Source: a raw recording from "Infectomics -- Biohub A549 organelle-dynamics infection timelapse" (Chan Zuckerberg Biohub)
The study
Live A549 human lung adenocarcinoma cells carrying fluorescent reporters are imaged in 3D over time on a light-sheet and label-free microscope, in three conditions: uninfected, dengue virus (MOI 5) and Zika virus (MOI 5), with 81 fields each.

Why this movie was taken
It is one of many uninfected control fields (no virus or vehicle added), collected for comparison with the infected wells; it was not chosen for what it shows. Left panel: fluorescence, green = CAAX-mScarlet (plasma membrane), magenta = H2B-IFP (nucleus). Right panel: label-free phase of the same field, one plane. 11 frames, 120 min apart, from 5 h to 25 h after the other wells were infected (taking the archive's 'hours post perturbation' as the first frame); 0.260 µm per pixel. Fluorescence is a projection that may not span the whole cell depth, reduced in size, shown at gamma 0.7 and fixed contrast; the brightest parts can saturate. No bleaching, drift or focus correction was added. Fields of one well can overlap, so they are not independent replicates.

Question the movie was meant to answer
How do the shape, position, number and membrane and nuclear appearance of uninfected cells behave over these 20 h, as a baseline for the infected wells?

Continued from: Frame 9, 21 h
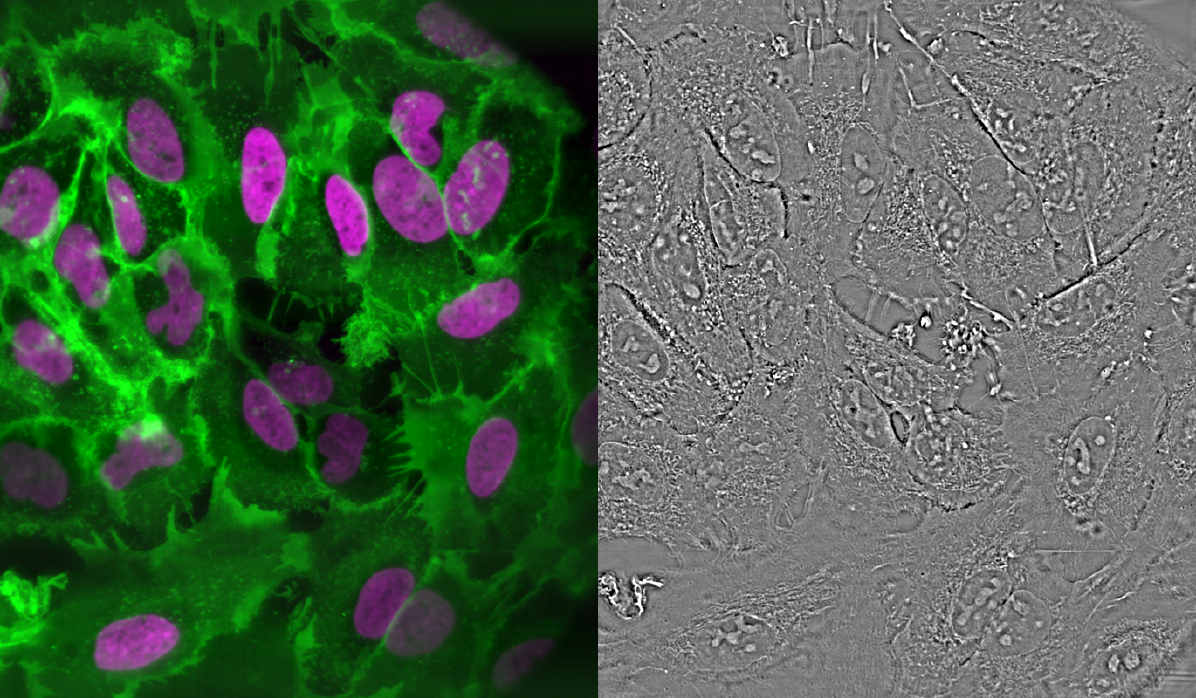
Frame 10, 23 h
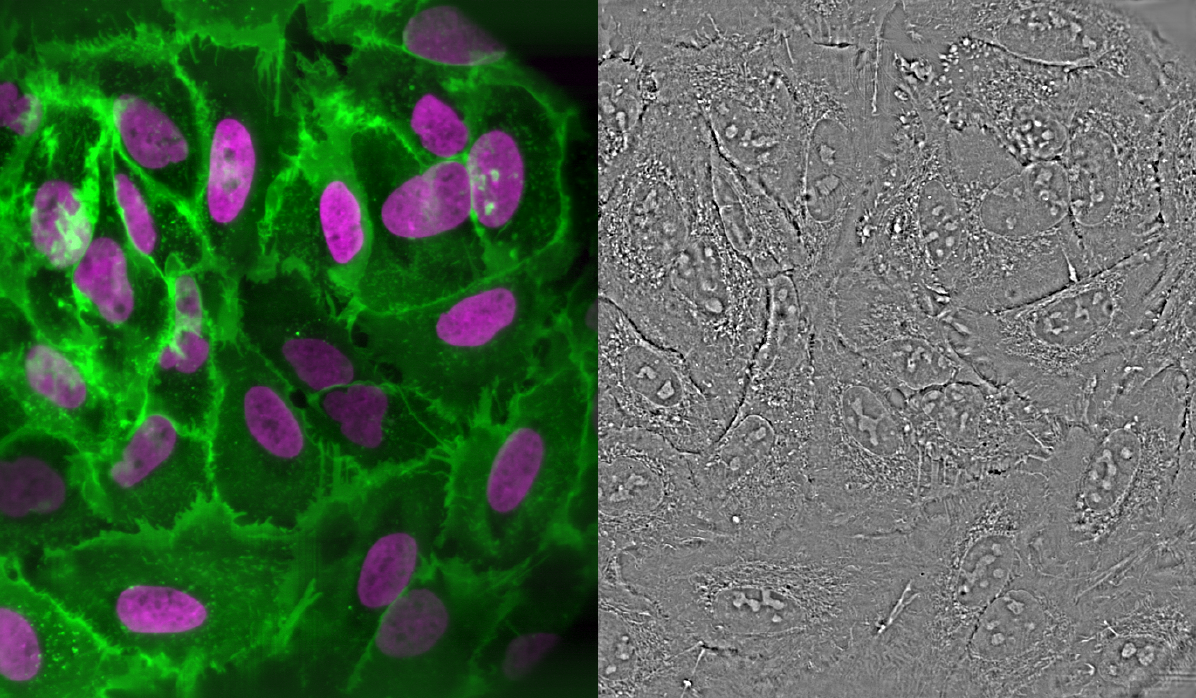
The sheet is now almost continuous, as cells spread and slide to fill the remaining space. Neighbours have covered the central opening except for a few small holes beside the dim daughters, and the granular CAAX-rich mass there is gone. It was therefore probably loose or cleared material, or a transient ruffled surface, rather than a stable cell. A cell with a strong H2B signal has entered at the lower-left edge, where another CAAX-rich clump lay. It is probably the missing sister of the lower-edge daughter: the two adjoin, and its H2B level is close to hers and two to three times that of other nuclei nearby. Migration of an unrelated bright neighbour is not excluded.

The recent daughters are settling unevenly into interphase. The lower daughter of the metaphase cell now has a smoother, oval nucleus, whereas its sister's is narrow and constricted beneath folded membrane, so crowding may add to any post-mitotic defect. One dim daughter is oval; the other remains notched. At upper right, a nucleus appears doubled, most likely through folding, since its area has hardly changed. The neighbouring bridge daughter is compact again, its H2B thread no longer visible. No mitotic chromosomes are visible.

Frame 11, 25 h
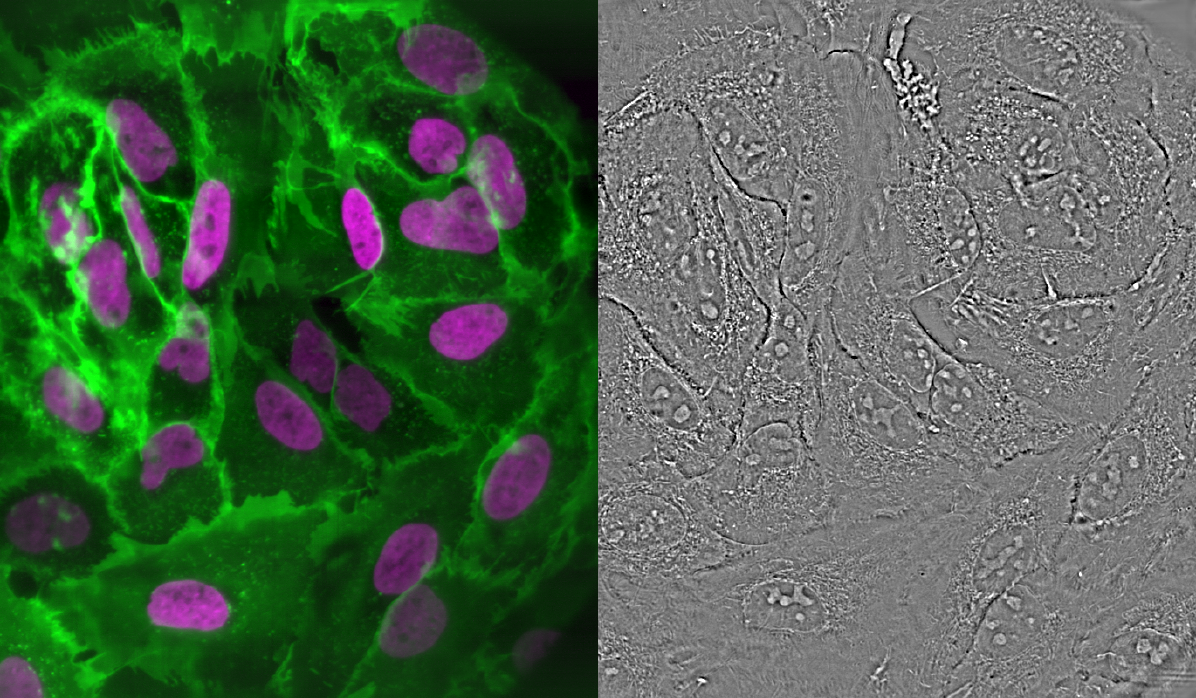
The near-continuous sheet is still being remodelled, and closure is locally reversible. A wedge of substrate has opened above the dim daughters, where there were only small holes at 23 h. The H2B-bright cell beside it has shifted away with a narrower nucleus, leaving thin CAAX tethers and straight spikes, probably retraction fibres from a withdrawing margin.

Nuclear shape is equally changeable. The notched dim daughter is now nearly oval while its sister has become angular, and the doubled-looking upper-right nucleus now reads as one deeply indented nucleus. The lower metaphase daughter's nucleus has become hooked, so my reading of it as settling was premature; its sister remains constricted. Crowding and cytoskeletal forces could cause this, though a post-mitotic defect remains possible in that pair.

A phase-bright granular patch near the top lies along a CAAX-rich, folded cell margin without clear H2B, so it is more likely ruffled membrane than debris. No mitosis or convincing cell death is visible here. Uninfected baseline therefore includes division, rounding, a probable chromatin bridge, CAAX-rich clumps and misshapen nuclei, none of which alone would indicate infection.

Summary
A549 cells spread, crawl and divide by switching between adhesive and rounded states. Protrusions extend the CAAX-labelled membrane over open substrate, contacts join neighbours, and mitosis temporarily reverses spreading. At 5 h the cells formed loose islands. By 11 h, bridges with smooth, concave edges suggested contractile tension between anchored cells. Rounded pairs at 7 h and 13 h were replaced within two hours by flattened cells with interphase nuclei, so they were probably dividing. A broad lower-right cell probably divided by 15 h and an upper-right cell by 17 h, the latter's daughters trailing an H2B thread. H2B showed condensed chromosomes at 17 h, in a cell at the lower edge, and a probable metaphase plate at 19 h, in the original lower-left cell. By 21 h, likely daughters had replaced the metaphase cell and a dim-H2B cell. No anaphase was caught, so lineages are inferred. Retraction fibres marked where rounding cells had withdrawn, and spreading daughters and neighbours refilled these spaces. The sheet was nearly continuous by 23 h, yet a wedge reopened by 25 h. Nuclei moved, turned and changed shape throughout.

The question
The movie answers it partly. Uninfected cells stay attached, move and gain contacts: bare substrate falls from about 15% of the field at 5 h to 5% at 11 h and under 1% at 23 h, with local reversal at 25 h. Visible nuclei rise from about 16 to 24, and about seven divisions can be inferred, but migration across the field edges and missed nuclei prevent a proliferation rate. Membrane ruffles, retraction fibres and CAAX-rich clumps come and go; lobed or notched nuclei recur from the first frame to the last. Mitosis is best supported at 17 and 19 h. H2B brightness falls by about a third between 5 and 7 h and more slowly later, with a similar early drop in two other fields of this well, so it is probably bleaching or illumination rather than chromatin loss. No death was convincingly seen, but two-hour sampling could miss it. One field cannot set the population baseline or show any difference from infection.

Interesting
1. The original lower-left cell had a lobed or notched nucleus from 5 to 17 h, yet reached apparent metaphase at 19 h, and its probable daughters had misshapen nuclei at 21–25 h. This could reflect inherited lamina or chromosome defects, or compression by neighbours. Confidence is moderate for the association, low for the cause. Faster 3D tracking, lamin and DNA staining, and sparse plating would separate these.

2. The upper-right daughters carried a fine H2B thread at 17–21 h, probably a chromatin bridge; in other human cells such bridges deform daughter nuclei (PMC12528419). Uninfected cells may thus missegregate spontaneously. Confidence is moderate. Minute-scale imaging with DNA and midbody markers would test it.

3. The central cell's weak H2B signal reappeared in two similarly dim nuclei at 21 h, their summed signal close to the mother's. Expression level may be inherited through division and could serve as a natural lineage tag. Confidence is moderate, as division itself was missed. Volumetric H2B tracking would test it.

4. CAAX-rich clumps without clear H2B appeared and vanished, notably at 9, 19 and 21 h. They could be shed or left-behind membrane, or folded ruffles. Confidence is low. Frequent 3D imaging with actin and death markers, plus mixed-colour CAAX cultures, would reveal their origin.

